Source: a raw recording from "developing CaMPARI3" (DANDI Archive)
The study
CaMPARI is a fluorescent calcium sensor that violet light converts permanently from green to red while calcium is high, marking active neurons. Its fluorescence also dims reversibly on binding calcium, so it can follow activity live. The authors expressed CaMPARI1 and candidate variants in mice with viral vectors and compared them by two-photon imaging of visual cortex.

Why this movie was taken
It is one of many recordings for that comparison. Living mouse phpV7-4 (P60) expresses CaMPARI1 variant 7 from a PHP.N-capsid virus injected retro-orbitally; depth 120 µm, excitation 950 nm. Visual stimulation was given, but its type and timing are not stored. Left: fluorescence, fixed contrast. Right: same area, fall below each pixel's 85th percentile in noise units, so dimming (a possible calcium rise) is white. Clip 0 to 59.6 s, 150 frames, 0.4 s apart, each averaging 12 raw frames, smoothed in space and time. It is a 172x172 px crop of a 512x512 field, chosen in place and time using the authors' traces, not at random. No scale; no motion or bleaching correction. Faint flickering mottle is noise; movement, bleaching, stray light or vessel shadows can also show.

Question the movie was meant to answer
Does this variant's fluorescence change during visual stimulation, and if so where and when?

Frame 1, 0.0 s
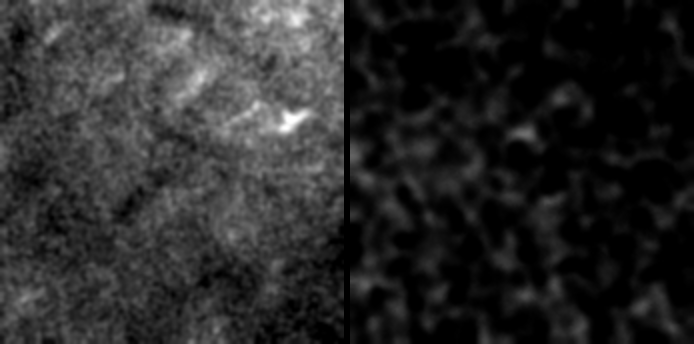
Neurons and their fine processes fill this patch of mouse visual cortex, 120 µm down, probably near the border of layers 1 and 2/3, which other work in this area places at about that depth (PMC7092962); there dendrites and axons intermingle above and among the upper cell bodies. They express CaMPARI1 variant 7, which is built from a calmodulin-based calcium switch joined to a photoconvertible fluorescent protein. In neurons generally, spikes and synaptic input open calcium channels; calmodulin then binds calcium and its target peptide, and this sensor's fluorescence falls, recovering as pumps and exchangers clear the calcium. The experiment asks whether visual drive produces such dimming, and whether it is confined to single cells or shared across the neuropil.

At the start, the tissue sits slightly below its bright level, by just under 2%, with weak patchy dimming over much of the neuropil. Two slightly stronger patches near the elongated and thin processes cannot be separated from noise in one frame. The brightest structure, compact with tapering arms, shows no clear dimming yet; it could be a small soma or a thick dendrite, though strong autofluorescence is possible. Diffuse signal between the processes suggests labelled neuropil, unevenly expressed or sampled, and the dark streaks are probably blood vessels, which lack sensor. No cell can yet be called active.

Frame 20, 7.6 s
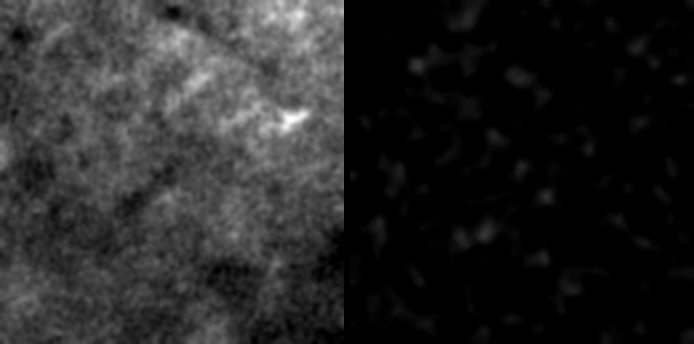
The neurons and neuropil brighten to a peak near 5.2 s and then slip back slightly, with no cell standing out as active. Weak, patchy dimming eases by 1.2 s, returns across most of the field at 2.0 to 2.4 s, is almost gone from 4.0 to 6.4 s, and reappears only as faint specks at 7.6 s. From the brief low at 2.0 s to the peak the tissue gains about 4%, and about half of that is lost again by 7.6 s. The two stronger patches at the start did not persist.

A shared fall in neuropil calcium could do this, as sensor molecules release calcium and regain fluorescence. However, the change is small, uneven in time and outlines no soma or dendrite, so a fluctuation in excitation or in overlying blood could do the same. The tissue does not move measurably sideways, and the changing sharpness of the fine processes is within the noise, so movement is not a supported cause. Bleaching alone would not explain recovery. The brightest structure is not steady: it gains about 3% by 4.4 to 5.2 s and falls by about 4% by 7.2 s, broadly following the tissue around it.

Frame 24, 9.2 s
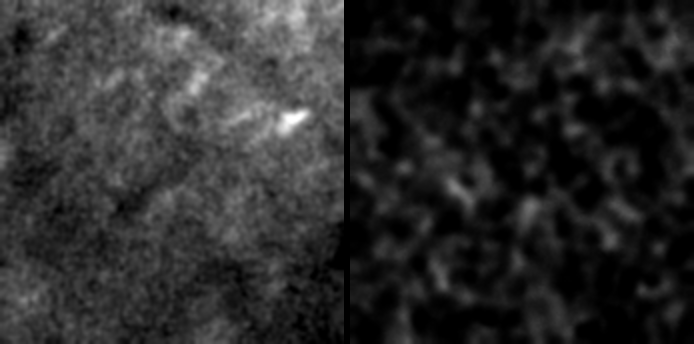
The neuropil begins to dim broadly, which would fit calcium rising together in many dendrites and axons. Dimming stays minimal through 8.4 s, then spreads at 8.8 s and strengthens across most of the tissue by 9.2 s, when fluorescence itself is nearly 3% lower. Visual drive or a shift in brain state could recruit so many processes at once, but without stimulus timing I cannot choose between them. Blood is another candidate: in mouse visual cortex, calcium-insensitive GFP also dims under two-photon imaging when gratings appear, an effect attributed to changing blood vessels (PMC12119086).

The strongest patch, beside the dark, probably vascular streak, emerges faintly at 8.4 s and grows in nearly the same place. Its curved outline might hint at cytoplasm around a nucleus, but similar loops occur elsewhere in the mottle, so I would not call it a responding soma.

The brightest structure has so far dimmed less than the tissue around it, by under 2% from 8.4 to 9.2 s, a difference near its noise. The tissue does not shift sideways as the dimming spreads, and small changes in the outline of the fine processes are no larger than noise, so movement is a weak explanation.

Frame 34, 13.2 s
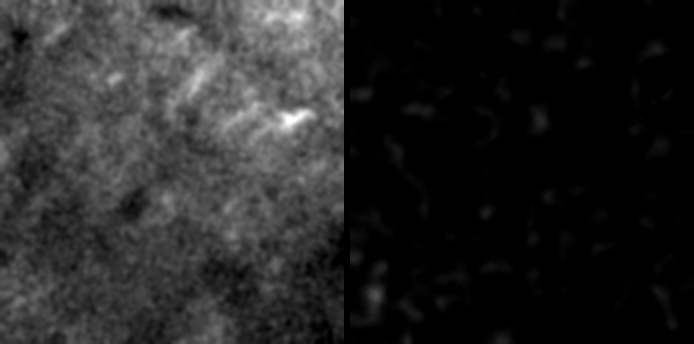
The neuropil reaches the trough of its first shared dimming at 9.6 s, about 3% down, and then recovers, as it would if calcium were being pumped out of many dendrites and axons and the sensor were releasing it. Dimming stays widespread through 10.0 and 10.4 s, falls sharply by 11.2 s and is nearly gone by 13.2 s after a slight relapse near 12.4 s, so the main episode lasts about two and a half seconds. Such a time course is plausible for calcium clearance, although CaMPARI1 itself releases calcium slowly in other work (PMC6202339) and the speed of this variant is not known. Bleaching would not reverse.

The tissue stays in place throughout, with no measurable sideways movement, and the vascular streak and neighbouring processes vary no more than noise would make them. A fluctuation in excitation or in overlying blood remains possible, because the whole field falls and rises together.

The patch beside the streak did not persist, and no soma stands out. The brightest structure also loses about 2% near the trough, less than its surroundings. A small patch of residual dimming far from it is too brief to interpret.

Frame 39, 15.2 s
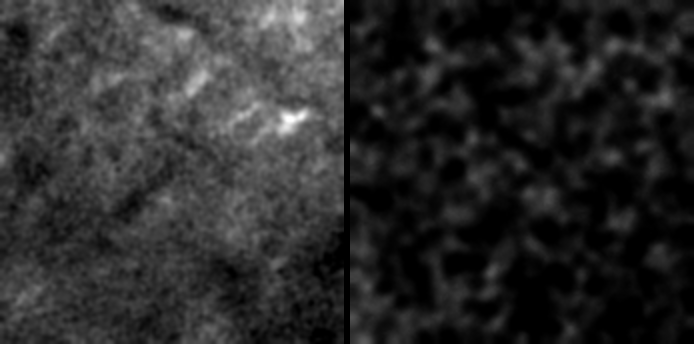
The neuropil enters another shared dimming, as if calcium were rising in many dendrites and axons at once. It stays near its bright level from 13.6 to 14.4 s, then dimming appears in scattered places at 14.8 s and across most of the tissue by 15.2 s, when fluorescence is nearly 3% lower. No soma or process is outlined.

This onset comes about six seconds after the last. The spacing could reflect repeated visual stimulation or a slow brain-state rhythm, but vascular pulsation or fluctuating excitation could also recur this way, and two clear episodes do not establish a rhythm.

The brightest structure now dims with its surroundings, by about as large a percentage as the tissue as a whole. A fall shared by neuropil and by this much brighter object fits a common influence on the whole field at least as well as activity in particular processes. The tissue makes no measurable sideways movement as the dimming begins, and the probable vessel's changing appearance is within the noise, so movement is not needed to explain the onset.

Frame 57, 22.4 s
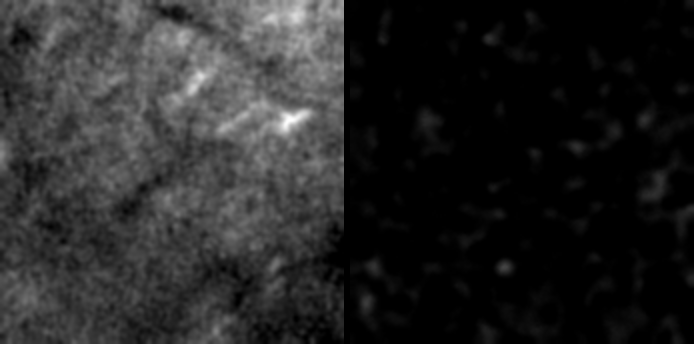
The neuropil stays in its second shared dimming and then recovers, and within it a small structure dims far more strongly, the first good candidate for a local calcium rise. The tissue-wide dimming is deepest at 15.6 to 16.0 s, about 4% down, eases by 17.6 to 18.0 s, partly returns at 18.8 s and is nearly gone by 21.2 s. It lasts longer than the first episode, so a regular rhythm looks less likely.

The local site, near the dark margin of the labelled tissue, appears weakly at 17.6 to 18.0 s, peaks sharply at 18.8 s with a curved tail, and leaves a remnant at 20.0 s. Before the event, frames from 12 to 17 s taken together show a small rounded bright body there, standing above its surroundings. At 18.8 s its core loses about 16% of its recorded brightness, against under 3% nearby, and it sinks into the background before reappearing by about 20.8 s. Calcium entering a small soma or a dendrite seen end-on, then being cleared, would do this, the tail perhaps following a process.

The tissue shifts sideways hardly at all, no matching brightening appears beside the site, and a separate bright speck close by stays lit. That argues against a sliding dark edge, though a very local change of depth is not excluded. Without stimulus timing, visual drive remains unproven.

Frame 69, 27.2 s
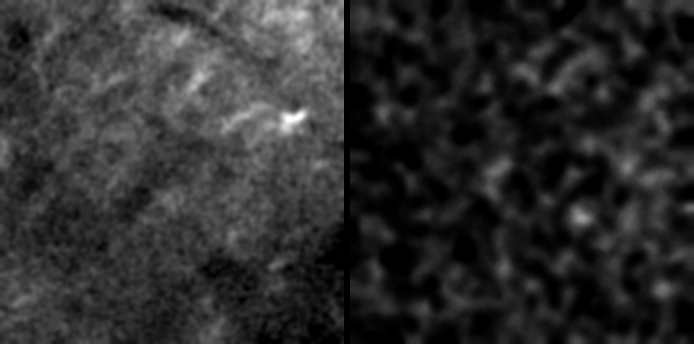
The neuropil rests near its bright level, then enters a third shared dimming, as if calcium were rising across many dendrites and axons. Dimming is minimal through 24.0 s, faint at 24.8 s, widespread by 25.6 s, level from 26.0 to 26.8 s and deepening again at 27.2 s, when fluorescence is about 3% lower. This onset builds more slowly than the earlier two and follows the second by about ten seconds rather than six, further weakening a regular rhythm. Near-full recovery beforehand argues against bleaching.

The brightest structure dims too, by about 5% at 27.2 s, at least as much as the tissue around it. The fall therefore is not confined to fine neuropil; whatever drives it reaches this structure as well, which suits a change in excitation or overlying blood and does not rule out shared calcium. The tissue does not move measurably sideways during the onset.

A curved band of dimming beside the elongated process at 27.2 s could be calcium in a neighbouring dendrite, but similar bands come and go in the mottle. The strongest spot rises above its surroundings only from 26.8 s, so I would not yet call it an active cell.

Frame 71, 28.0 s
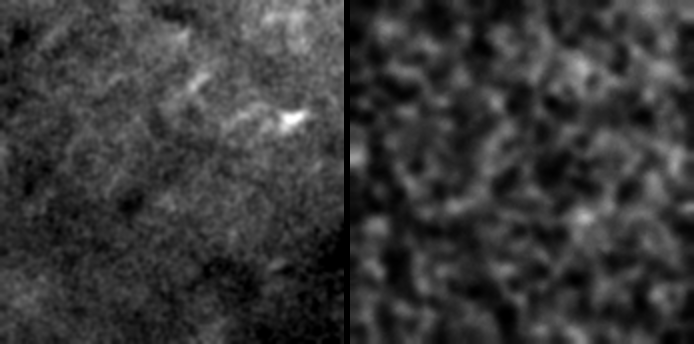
The neuropil dims further and more widely, as if calcium were still rising, or being held high, across many dendrites and axons. Dimming strengthens by 27.6 s and covers most of the tissue by 28.0 s, when fluorescence is about 5% below its bright level, deeper than in either earlier episode. The tissue makes no large sideways movement, and the vessels and fine processes change no more than noise allows, so movement is not needed to explain it. A shared drop in excitation, or more blood in the light path, remains possible.

The strong spot I hesitated over at 27.2 s persists in place through 28.0 s, but its surroundings catch up and another patch near the elongated process is now as strong. Its excess over the shared dimming is already shrinking, and temporal smoothing prolongs signals, so it is only a weak candidate for local calcium. The curved band broadens into a diffuse patch, which weakens the idea of one active dendrite.

The brightest structure remains dimmed by 4 to 5%, close to the fall in the field as a whole.

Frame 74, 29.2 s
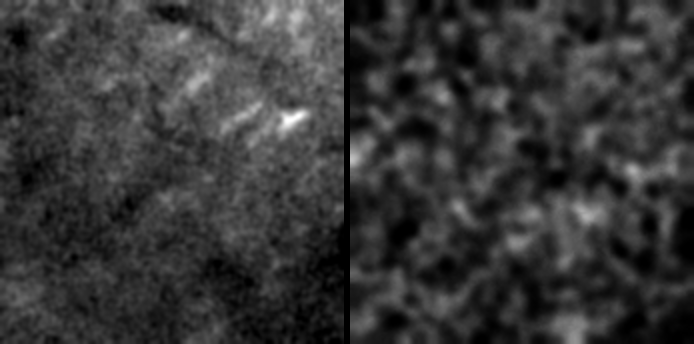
The neuropil holds its third shared dimming through 28.8 s, nearly 6% below its bright level, and only begins to brighten by 29.2 s, as if calcium stayed raised across many dendrites and axons and was just starting to be cleared. Recovery is partial and uneven, with the tissue above the brightest structure easing more than the area below it.

The tissue keeps its place through this plateau, apart from a sideways displacement too small to matter, and the elongated process and probable vessels vary within the noise. Movement is therefore a poor explanation for the deepest dimming so far. A field-wide drop in excitation, or greater blood volume above this plane, is still possible.

The candidate local site below the brightest structure stays in place, but by 28.4 s it dims little more than the neuropil around it. Its clear excess lasted only about a second near 27.2 s, and it spreads into an irregular patch by 29.2 s, so it does not make a convincing separate calcium event.

The brightest structure is dimmed by about 5%, as much as the tissue overall, so it does not stand apart from this episode.

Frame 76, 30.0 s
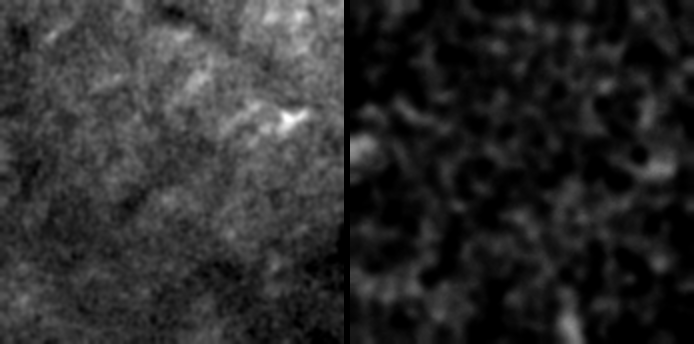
The neuropil recovers about half of its third shared dimming, as if calcium were being cleared from many dendrites and axons and the sensor were regaining fluorescence. Fluorescence climbs from nearly 6% below its bright level at 28.8 s to about 3% below at 30.0 s. What remains is as deep as the trough of the first episode, so the neuropil is not yet back at rest, and the episode has already lasted about five seconds. The rise takes little more than one second, so a partial return of excitation or a fall in overlying blood could also explain it. The tissue does not move measurably as recovery starts.

Three small patches outlast the general fall: one below the brightest structure, one at the left margin and one near the lower margin. Calcium may be clearing more slowly there, but noise or temporal smoothing could leave such remnants, and two of them lie at the edge of the view. The patch just below the brightest structure is not the site followed since 27.2 s, which lies well away from it and has merged into the general dimming.

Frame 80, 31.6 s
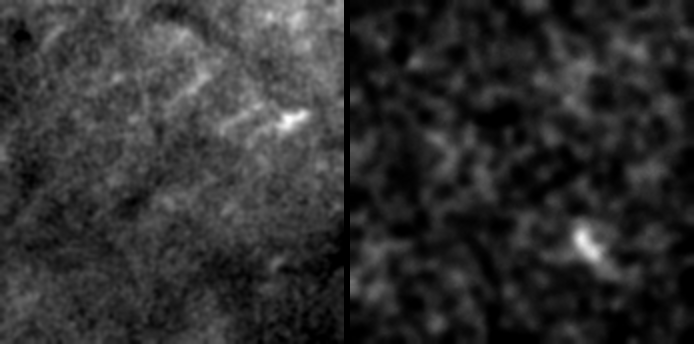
A small site at the edge of the poorly labelled dark region dims strongly while the neuropil dims again around it, as a local calcium rise in a small soma or dendrite would produce on top of a shared change. The neuropil had not finished recovering: it is still about 2% below its bright level at 30.4 to 30.8 s, then falls to nearly 4% below by 31.6 s, a second trough of the third episode as deep as the earlier shared dimmings. The three remnants do not develop further.

The site appears faintly at 30.8 s, strengthens at 31.2 s and elongates into a short curved band by 31.6 s. It is the same place that dimmed at 18.8 s, with most of the two areas overlapping. The small rounded bright body seen there between events again sinks into its surroundings, its core losing about 13% of its recorded brightness against about 4% nearby. Recurrence in one labelled structure strengthens the case for an active process or small cell.

The tissue does not move measurably sideways and no paired brightening appears, so a sliding dark edge is unlikely, though a brief local shift in depth is not excluded. The brightest structure dims by about 4%, like the field.

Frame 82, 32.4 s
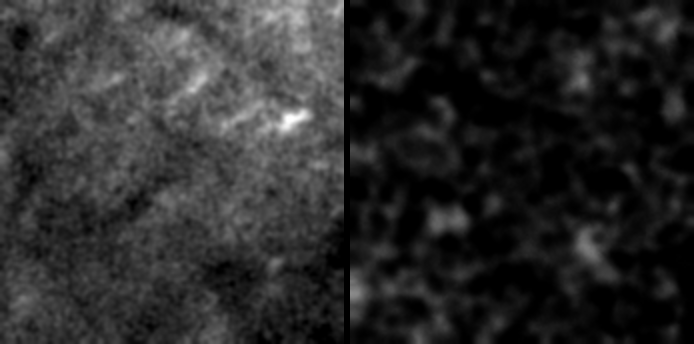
The local site at the edge of the poorly labelled region begins to fade, as it would if calcium were being cleared from a small neuronal structure and the sensor regaining fluorescence. Its dimming is still strong at 32.0 s and weaker by 32.4 s, but the small bright body has regained only about a third of its usual brightness above its surroundings, about one and a half seconds after the event first appeared. It keeps its position and curved outline as it weakens, while the brightest structure and nearby processes do not move measurably. That favours a local calcium transient over a sliding dark edge.

The surrounding neuropil recovers only partly from its second trough over the same interval, from nearly 4% to about 2.5% below its bright level. The local event therefore coincides with a shared dimming, but is much deeper than it.

A new paired patch strengthens by 32.4 s beside the central, probably vascular streak. It is weaker than the local site, and noise, a vessel shadow or neuronal calcium could each produce it.

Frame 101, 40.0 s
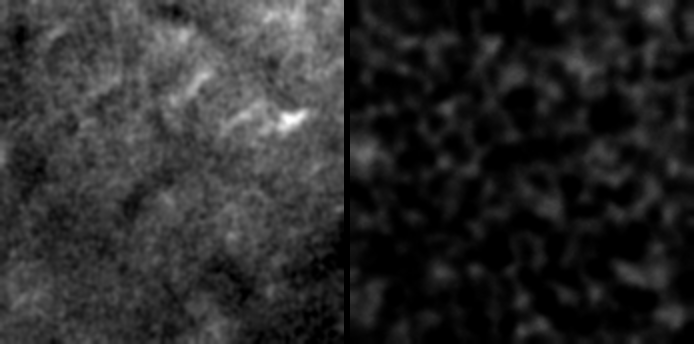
The neuropil settles into its quietest state since the third episode and then dims again, as if calcium stayed low for several seconds before rising across many dendrites and axons. Dimming is faint by 33.6 s and almost absent at 36.0 and 37.6 s, then returns across most of the tissue by 38.8 s, is deepest at 39.6 s, about 3% down, and is already easing by 40.0 s. The bright level at 37.6 s matches that at 24 s but lies about 1.5% below the peak at 5.2 s, so any slow loss of signal is small compared with the episodes. This fourth episode starts about 14 seconds after the third, a longer gap than the earlier ones, so a regular rhythm looks still less likely.

The small bright body at the edge of the poorly labelled region regains its usual brightness by 33.6 to 34.0 s, so its second event was fully reversible. It does not dim on its own during the fourth episode.

The brightest structure dims by nearly 4% at 39.6 s, along with its surroundings. The tissue does not move measurably at the onset. The paired patch near the vascular streak has largely faded by 33.6 s, and no soma is outlined.

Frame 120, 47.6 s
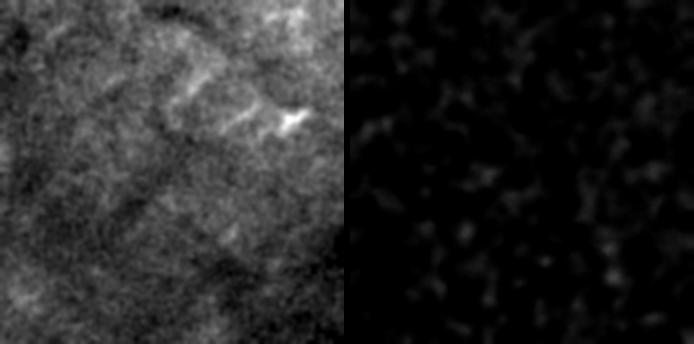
The neuropil recovers from its brief fourth dimming and passes through a fifth of similar depth but longer duration, as if calcium rose across many dendrites and axons and was cleared again. Dimming is nearly gone by 41.2 s and patchy at 42.4 s. It becomes widespread by 44.0 s, eases partly near 45.2 s, is strongest at 46.0 s, nearly 4% down, and is mostly gone by 47.6 s. The two troughs, at 44.4 and 46.0 s, recall the double troughs of the second and third episodes. The fifth begins only about five seconds after the fourth, so the intervals are irregular.

The brightest structure dims by about 5% at 46.0 to 46.4 s, at least as much as the field as a whole. A field-wide fluctuation of excitation or of overlying blood would reach it in this way, though shared calcium is not excluded. The tissue makes no sideways movement of note during the dimming, and the vascular streak's apparent length varies within the noise.

A curved patch above the brightest structure at 42.4 s is lost by 44.0 s, and no soma or dendrite is outlined. Visual drive remains unproven.

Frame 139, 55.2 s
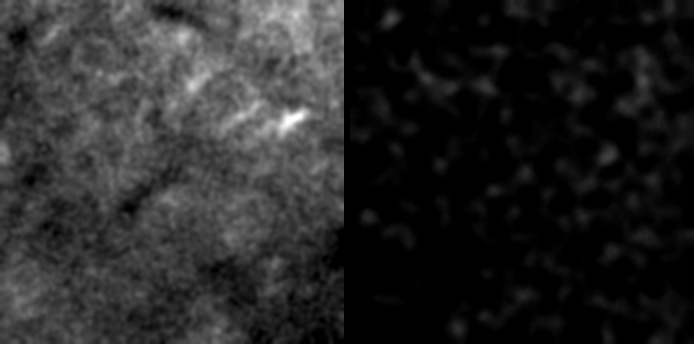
The neuropil stays near its bright level for several seconds, then passes through a sixth shared dimming, as if calcium rose briefly across many dendrites and axons and was cleared. Dimming is least at 48.8 s, stays faint through 51.2 s, becomes patchy at 52.8 s, covers most of the tissue at 54.0 s with fluorescence about 3% lower, and is mostly gone by 55.2 s. This onset follows the fifth by roughly eight seconds, so the spacing remains irregular, and recovery again argues against bleaching as the cause.

The tissue moves sideways by only a small fraction of the width of the fine processes, and the central vascular streak's apparent changes in length are within the noise, so movement again explains little. The brightest structure dims by 3 to 4% at 53.6 to 54.0 s, much as its surroundings do, which keeps a field-wide fluctuation in excitation or overlying blood plausible.

A curved band at 52.8 s and a rounded patch near the streak at 54.0 s do not persist and are no stronger than other mottle. No neuron can be called visually responsive.

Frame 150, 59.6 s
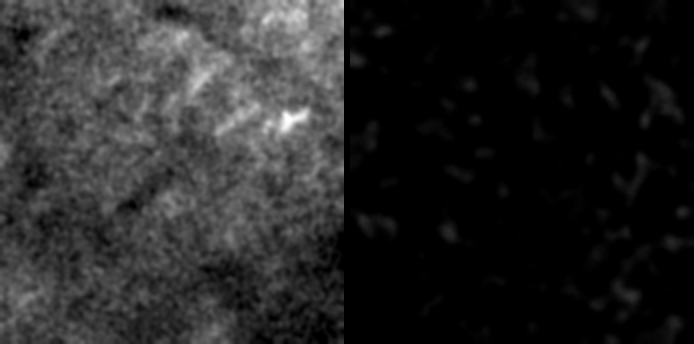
The neuropil stays near its bright resting state to the end, with no seventh shared dimming, as if calcium stayed low across most dendrites and axons. Faint, scattered dimming persists through 56.0 s and thins further by 58.8 to 59.6 s. Fluorescence ends level with the bright periods at 24 and 37.6 s, but about 1.6% below the peak at 5.2 s. A small slow loss, by bleaching or drift, is therefore possible, though it is much less than the reversible episodes.

The only fairly stable local dimming, at the margin nearest the brightest structure, lasts from 56.8 to 58.0 s and nearly vanishes by 58.8 s. A small calcium transient could do this, but it is weak, lies at the edge of the view, outlines no soma or dendrite, and could be noise prolonged by smoothing.

Overall, the tissue dims reversibly and irregularly, and the brightest structure takes part. Shared calcium activity, changing blood and excitation fluctuation remain unresolved for these episodes. The small bright body beside the poorly labelled region, which dimmed deeply at 18.8 and 31.6 s, is the best candidate for an active neuronal structure, but neither its calcium nor a visual response is established.

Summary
Neurons in this patch of visual cortex express a sensor whose calmodulin switch dims the fluorescent protein when calcium binds; calcium removal restores the light. Dendrites and axons dominate the labelled tissue, and no large soma is clearly resolved.

The tissue starts slightly below its bright level, peaks near 5.2 s, then dims by 3 to 6% and recovers in about six broad episodes: 8.8 to 11.6 s, 14.8 to 21.2 s, 24.8 to 33.6 s (the deepest, at 28.4 to 28.8 s, with a second trough at 31.6 s), 38.8 to 41.2 s, 43.6 to 47.6 s and 52.8 to 55.2 s. Their spacing and duration are irregular. The brightest structure dims in most of them too. Bright levels after 20 s lie only 1.5 to 2% below the peak, so net bleaching is small.

One small rounded bright body, beside the poorly labelled region, dims far more: its core falls about 16% at 18.8 s and 13% at 31.6 s, sinking into its surroundings and returning each time within about two to three seconds. Sideways movement is negligible. Local calcium entry is the leading explanation there; the broad episodes could be shared calcium, excitation drift or changing blood.

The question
The movie answers this partly. The fluorescence does change: shared dimming covers most of the tissue at 15.6 and 28.8 s, is only half recovered at 30.0 s and is nearly absent at 59.6 s. It spreads across neuropil and the brightest structure alike. On top of it, one labelled site dims deeply and reversibly, twice, in the same place.

Whether visual stimulation caused these changes is not answered, because stimulus timing is missing. A related CaMPARI study used 4 s gratings separated by 4 or 8 s of grey (PMC9871923), but the shared dimming here shows little component at either the 8 s or the 12 s cycle that this would give. The movie also cannot prove that the dimming is calcium. It therefore does not establish that this variant reports a visual response, nor that it fails to; the clip was chosen to include a clear local dip.

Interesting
1. The neuropil dims broadly, and across the field the fall grows almost in step with resting brightness. One common factor could do this, such as excitation or blood, but evenly shared calcium would look similar. In mouse visual cortex, calcium-insensitive GFP also dims when gratings appear (PMC12119086), while real neuropil calcium signals are coherent over at least 200 µm (PMC5519560). Confidence that it is neuronal is low. Record stimulus timing, running and pupil size, alongside a calcium-insensitive fluorophore.

2. The small body that dims at 18.8 and 31.6 s may be a small soma or a dendrite seen end-on. Both events coincide with a second trough of a shared dimming. Confidence that it is a real local event is high, and that it is calcium moderate; a brief local depth shift is not excluded. A second recording from this mouse, at 80 µm, also shows irregular shared dimming with a compact site that dims much more. Repeat with a vessel dye, depth tracking and a second calcium sensor.

3. The brightest structure dims by 3 to 5% in most episodes, close to the field's raw percentage, though less in the first. It is therefore not a fixed, unresponsive reference. It may be a cell, a dendrite or partly autofluorescent material; emission spectra and unlabelled tissue would tell.

